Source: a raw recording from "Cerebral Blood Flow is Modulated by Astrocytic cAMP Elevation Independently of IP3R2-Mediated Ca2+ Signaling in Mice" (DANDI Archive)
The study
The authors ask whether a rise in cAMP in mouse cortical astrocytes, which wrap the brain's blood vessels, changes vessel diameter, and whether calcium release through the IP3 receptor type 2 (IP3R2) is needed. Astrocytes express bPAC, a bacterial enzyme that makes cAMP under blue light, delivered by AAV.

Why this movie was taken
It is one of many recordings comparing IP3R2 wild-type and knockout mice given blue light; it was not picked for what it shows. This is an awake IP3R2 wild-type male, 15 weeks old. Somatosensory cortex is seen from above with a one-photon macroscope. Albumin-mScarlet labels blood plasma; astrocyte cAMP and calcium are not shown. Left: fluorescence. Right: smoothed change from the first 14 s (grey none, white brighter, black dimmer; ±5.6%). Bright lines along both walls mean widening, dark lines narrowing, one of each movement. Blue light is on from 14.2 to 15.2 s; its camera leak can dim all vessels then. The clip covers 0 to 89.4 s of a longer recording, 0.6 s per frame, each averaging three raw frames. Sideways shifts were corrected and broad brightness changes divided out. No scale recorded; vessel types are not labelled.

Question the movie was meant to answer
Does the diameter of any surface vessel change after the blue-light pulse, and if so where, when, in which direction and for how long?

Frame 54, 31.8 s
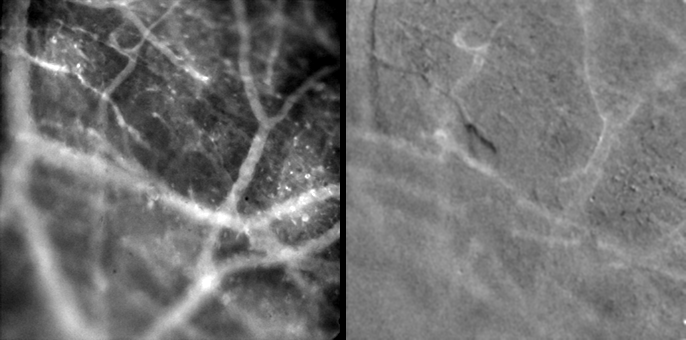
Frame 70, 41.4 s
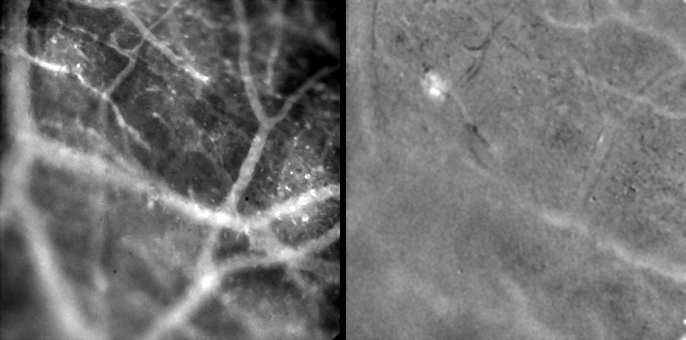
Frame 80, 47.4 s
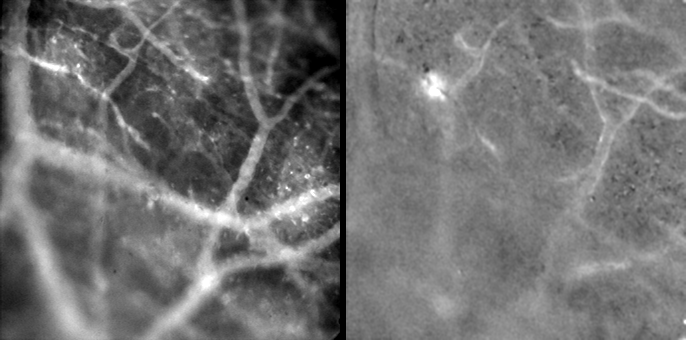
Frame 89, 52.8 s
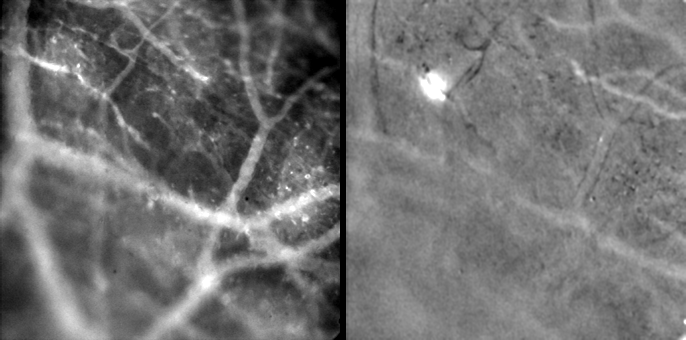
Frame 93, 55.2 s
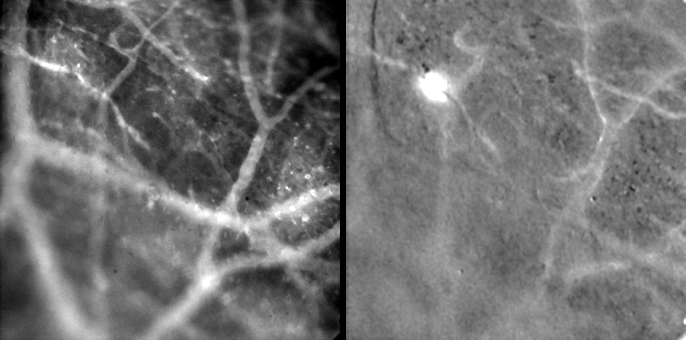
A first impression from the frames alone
Focal bright patch appears, grows, then fades at its centre while its halo spreads: possible brief albumin escape. Seen: no patch before the pulse. Bright specks appear beside the fine vessel at about 32-33 s, become two lobes by 40.8 s, and merge into the strongest signal on the map by 53-58 s. The patch grows whether the arterioles are wide or narrow. From about 66 s the centre fades and the edge becomes diffuse, with the fine vessel crossing it as a darker line. Inference: a short-lived leak of labelled albumin that ends and disperses would give this order. The darker line fits, because a vessel that is already bright changes little in fractional terms when the tissue around it brightens. Onset about 17 s after the light could be coincidence, movement injury, light stress or an endfoot or barrier effect; one event cannot choose between them. A cell taking up or carrying label, or local defocus, is also possible.

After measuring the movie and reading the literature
Brief plasma leak from one small brain-surface vessel
In 1 of 6 recordings of awake mice, one small surface vessel appears to leak fluorescent blood plasma for about 30 seconds and then largely stop, after which the spilled label spreads out, but nothing shows that the blue light or the astrocytes caused it.

Limits first. This is one event in one of six movies. No unstimulated recording, depth information, second tracer or unprocessed file was available, so cause and layer are untested, and the late total signal is not conserved as I first believed.

Plasma labelled with fluorescent albumin should stay inside brain vessels. Here a patch appears outside one. Tissue on both sides of a fine surface vessel brightens from about 32 s and grows for nearly 30 s to about twenty times the variation elsewhere in the field.

The order of events points to escape and spread. The centre peaks at 59 s and outer rings progressively later, to 81 s; the centre loses two thirds of its gain while the 25-32 px ring keeps 84%. Width grows under every background reference tried. The same ring test fired at none of 1,036 other positions in this movie and at 8 of 5,780 in the others. A spreading source fits better than a static one or any fixed shape. Against a simple account, the total falls 25-33% from its maximum by 87 s under fixed references.

The first reader explained the dark line as a fractional effect. That is incomplete: the vessel beside the site falls to 0.61 of its contrast, the lowest of 20 windows, and below its starting brightness. A plug, constriction or compression would fit; none is shown.

A link to light or astrocyte cAMP is not supported: one point in a lit field, 17 s after the pulse. The other five stimulated movies show no full event, although a half-strength copy would have been found in all of them. A knockout shows a smaller candidate at the frame edge 68 s after light. Brain movement near 33 s is a possible trigger, yet similar movements did nothing. The vessel crosses over the arteriole and may be meningeal; a related method leaves dural vessels visible, but depth tests failed.

Could processing have made it? Frame averaging (0.6 s), resizing and shift correction cannot create a 30 s local rise. The baseline-change map clips but the fluorescence panel shows the patch. Division by broad brightness could alter the faint halo and late total. Two-dimensional projection hides depth, and the excerpt may miss earlier leaks or the ending.

The nearest opened paper follows single-vessel leakage in disease models; the source paper was not in the open set. What is left as new is one brief, self-ending event seen throughout.

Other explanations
1. Light-driven astrocyte cAMP opened the barrier: about 5%. For: onset 17 s after light, n = 1. Against: one point in a lit field, no full event in 5 other stimulated movies with good detection. Knockouts also carry bPAC, so they do not test cAMP.
2. Photodamage from blue or continuous 560 nm excitation, as cause of a leak: about 15%. Untestable without no-light recordings.
3. Movement injury, as cause of a leak: about 20%. Motion peaks at 24.0, 33.0 and 38.4 s, but also at 14.4 and 72.6 s with no new patch; the flank rise (31.8 s) slightly precedes the 33.0 s peak.
4. Defocus or tissue movement producing the patch: about 4%. The rise lasts 30 s through repeated movements, with no similar patch elsewhere in the field.
5. A cell taking up or carrying label: about 5%. It would not keep widening to sigma 17-20 px while the centre fades.
6. A deeper vessel filling or dilating: about 5%. The patch is nearly round and does not follow a vessel, and rings do not rise and fall together.
7. Processing artefact: about 2%. See full report.

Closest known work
Nearest opened: PMC12543165 (passages). Same: real-time tracer escape from single brain vessels in living rodents. Different: seizure and inflammation models, injected small dextran, two-photon, no brief self-ending event in the passages returned. Left as new: one start-to-finish event without injected dye or deliberate vessel injury.
PMC10487464 (opened, passages): apparently the same laboratory (inferred), same tracer, macroscope and thinned skull in awake mice; measures diameter, no leak in the passages; says dural vessels are visible.
PMC9606131 (opened, passages): albumin-tracer paper; barrier permeability after lipopolysaccharide, not a spontaneous focal event.
PMC13661524 (opened, passages): surface vessels leak more than capillaries in Huntington's mice; not a brief event.
PMC3938546 (opened, passages): dural versus cortical vessels through thinned skull; no leak event in the passages.
PMC3620435 and PMC4182195 (abstracts only): drug-induced plasma protein escape in mouse dura, measured in bulk.
PMC6362239 (abstract only): laser removal of endfeet.

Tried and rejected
Conserved total after 61 s: claimed from the free-offset fit, withdrawn after four fixed references.
Vessel depth from displacement and edge sharpness: correlations weak and mixed; the fine vessel (0.25-0.30 per px) overlaps the looped arteriole (0.32), so no verdict.
Leak rate against vasomotion: r = -0.47 at zero lag, shifted-null SD 0.17; motion contaminates both, not claimed.
Physical diffusion coefficient: no scale; global fit (3.5 px2/s with loss) and late slope (about 6 px2/s) disagree, so brain tissue and open fluid cannot be told apart.
Matching this field to the same mouse's other recording failed: 6 inliers at an implausible scale.
A check failed on a missing module.

